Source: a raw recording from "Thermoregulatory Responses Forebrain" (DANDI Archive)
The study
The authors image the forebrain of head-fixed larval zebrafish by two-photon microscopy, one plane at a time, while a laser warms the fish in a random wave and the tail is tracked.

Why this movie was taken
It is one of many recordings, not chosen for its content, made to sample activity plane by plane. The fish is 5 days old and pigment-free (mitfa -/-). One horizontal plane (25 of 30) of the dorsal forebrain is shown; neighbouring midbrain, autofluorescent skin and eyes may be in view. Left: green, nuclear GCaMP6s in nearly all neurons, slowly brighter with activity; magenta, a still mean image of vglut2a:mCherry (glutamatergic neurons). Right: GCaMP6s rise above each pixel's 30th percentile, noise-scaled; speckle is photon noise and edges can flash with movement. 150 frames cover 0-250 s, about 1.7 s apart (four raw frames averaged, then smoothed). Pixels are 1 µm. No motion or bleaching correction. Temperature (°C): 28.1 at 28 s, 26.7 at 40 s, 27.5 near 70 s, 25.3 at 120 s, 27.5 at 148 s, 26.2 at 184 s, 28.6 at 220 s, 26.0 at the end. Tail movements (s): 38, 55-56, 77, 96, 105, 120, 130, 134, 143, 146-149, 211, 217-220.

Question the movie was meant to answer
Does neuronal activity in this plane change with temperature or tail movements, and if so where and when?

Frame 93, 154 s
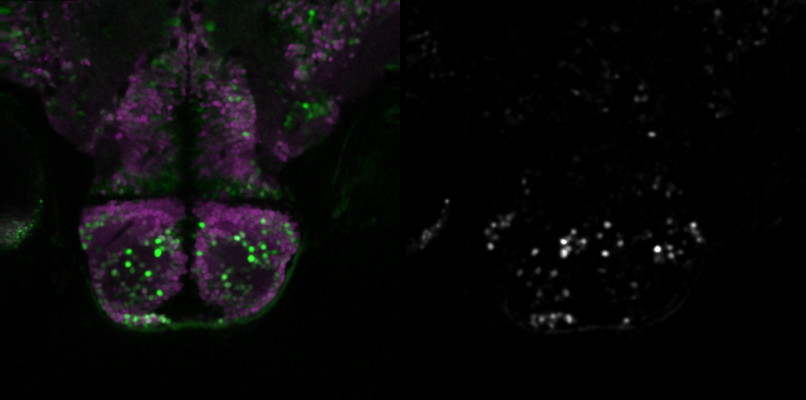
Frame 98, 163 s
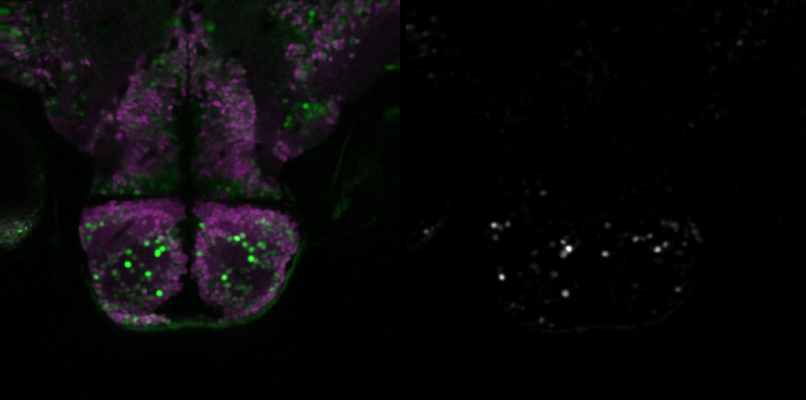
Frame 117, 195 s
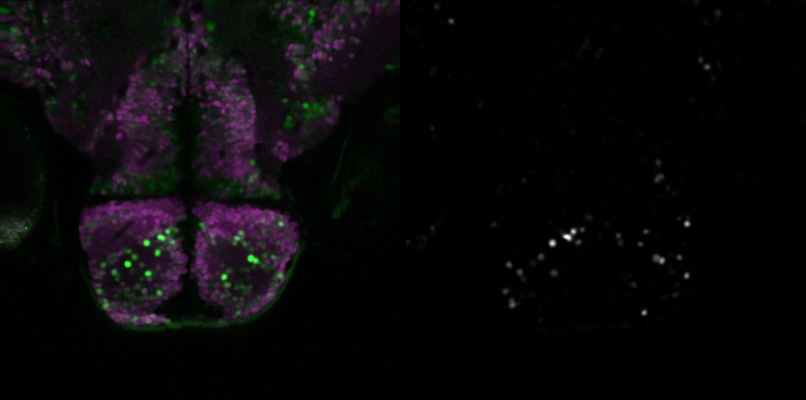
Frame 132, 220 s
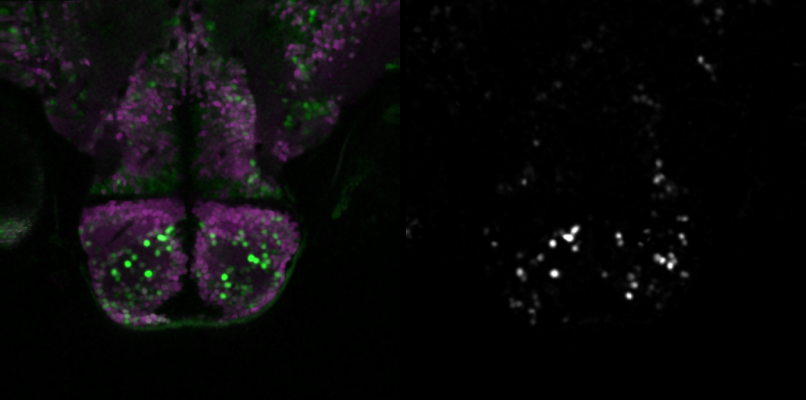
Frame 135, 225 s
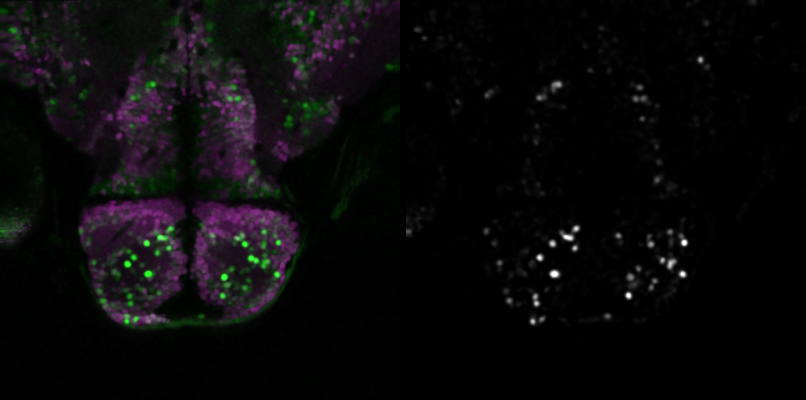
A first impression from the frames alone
Two opposed telencephalic sets alternate with temperature without swimming. Seen: cool-phase nuclei beside the row are bright at 163 s, row members return weakly by 171 s, the cool-phase group reappears at 185 s, and the row is bright again at 195-220 s. Nuclei keep their lateral positions and no tail movement is listed from 149 to 211 s. My notes found little change in quiet tissue here. Established: larval zebrafish have neurons excited by warming and others by cooling. Inference: these could be opponent thermal ensembles in the telencephalon. The short lag for nuclear calcium and heat-linked tissue shifts mean that nuclei moving through focus could produce part or all of the pattern.

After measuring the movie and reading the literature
Warm and cool forebrain cells take turns
In one young zebrafish, 22 forebrain cell nuclei brightened when the water warmed and 20 others when it cooled, even in a 45-second stretch with no detected swimming; this fits warming and cooling cell types already published from this dataset, but a small heat-linked shift of the tissue may add to the cool half.

The cool half of this finding has one test against it, so that comes first. The tissue slides by about a pixel as the bath warms (r=0.78), and the pattern of quiet tissue also follows temperature. When those are regressed out, the cool set loses its link to temperature (partial r 0.03; 0.00) while the warm set keeps it (0.73, 0.47). The decisive test, a calcium-insensitive label or depth registration, cannot be run here.

What is seen is solid. Of 92 active telencephalic nuclei, 22 were called warm and 20 cool from the first 88 frames alone. In the first reader's window 21/22 and 18/20 kept their sign; in its swim-free part, 163-208 s, the set averages followed temperature at 0.96 and -0.89. The order the reader described holds: cool set bright at 163 s, warm set weakly back at 171 s, cool again at 186 s, warm again by 200 s. Randomised temperature traces rarely gave as many tuned nuclei (p=0.001 warm, 0.008 cool).

Several controls still favour neurons for both sets. 123 quiet nuclei change by about 0.03 dF/F per degC, tuned ones by about 0.6. In 38 of 42 tuned nuclei the off phase still shows a nucleus in place. When only frames with closely matching quiet tissue are compared, 20/22 warm and 20/20 cool nuclei change in the expected direction; in held-out frames 20/22 and 16/20 do. I put neural origin at about 90% for the warm set and 80% for both together.

The layout is less orderly than first described. Both sets lie in both lobes; cool cells lean towards the rim, weakly and in one fish. The glutamatergic marker does not separate them. Cool cells also respond to falling temperature. Once temperature is accounted for the sets do not oppose each other (residual +0.17): they have opposite tuning, not shown mutual inhibition.

Repetition is limited. One of five other movies, at the same level, repeats it in part (16/20 warm and 20/25 cool keep sign; but only 3 warm and 8 cool strongly tuned, and shift-plus-pattern regression removes both). The rest are weak, cool-only or negative.

The source paper, PMC10310322, already reports forebrain-enriched heating and cooling classes from this dandiset and stabilised the scan against heat expansion. This movie is best read as a single-plane view of those classes, with little left as new.

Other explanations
1. Heat-linked depth or tilt change. About 8% as main cause for W, about 17% for K; a contribution to K is likely. For: y-shift r=0.78 with temperature; y-shift, its square and drift explain 60% of K and 43% of W; K vanishes in regressions; quiet-tissue match drops 0.023 per degC. Against: 123 quiet nuclei barely change; off nuclei stay visible in 38/42; matched-position and matched-pattern pairs keep the effect. Axial sensitivity was not calibrated.

2. Swimming or arousal. About 3%. For: small positive swim weights (W 0.23, K 0.17). Against: swim-free window and frames >12 s after swims. Undetected motor drive or internal state is untested.

3. Direct temperature effect on GCaMP brightness. Under 3%. It should move all nuclei the same way; quiet nuclei mean slope 0.007 per degC.

4. Mutual inhibition between the sets beyond shared input. About 5%. The residual W-K correlation is positive, +0.17; one earlier residual, after shift and drift but not temperature were removed, was -0.23.

5. Processing. The 4-frame averaging and 1-2-1 smoothing raise correlations and blur timing, but both nulls keep that autocorrelation; I used the left green panel, not the baseline-scaled right panel. Smoothing cannot create opposite signs in neighbouring nuclei. Display gamma was inverted and few pixels are saturated (0.03%). Missing motion correction was addressed by in-plane registration only. Excerpting: the clip is 600 of 1,182 raw frames, so the rest is unchecked.

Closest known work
PMC10310322 (opened, passages read). Same: dataset, fish line, stimulus, and heating and cooling classes enriched in the forebrain. Differs: classes pooled over at least 15 fish each, not simultaneous alternation in one plane. K here mixes low level with falling temperature and looks closest to cluster 4, which is my inference. Left as new: only a possible core/rim layout, weak in one fish.
PMC11471146 (abstract only, not opened): rearing and parental temperature alter the telencephalic response to alarm cue; a different question.
Haesemeyer et al. 2018, cited by the source for stabilisation and earlier heat imaging, was not found in the search and not opened.

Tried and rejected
Registration first failed on a library argument, rerun in a check. Rejected: swimming as the cause, indicator temperature dependence, vglut2a identity separating the sets, mutual antagonism, mirror-symmetric map. Not rejected: a depth contribution to K.
Results against my reading: K partial r 0.03 and 0.00; K only -0.58 over all of frames 89-150; second-fish partial r 0.12 and -0.10 with three components; second-fish warm count p=0.09; second-fish held-out matched-pattern pairs W only +0.04 (14/20), K -0.18 (20/22); three of five other movies negative or mixed, one cool-only.
The first segmentation missed some bright nuclei; a looser one (167 active) gave 20 warm and 13 cool against 0.5 and 1.5 by shift, with weaker cool hold-out, 28/41.

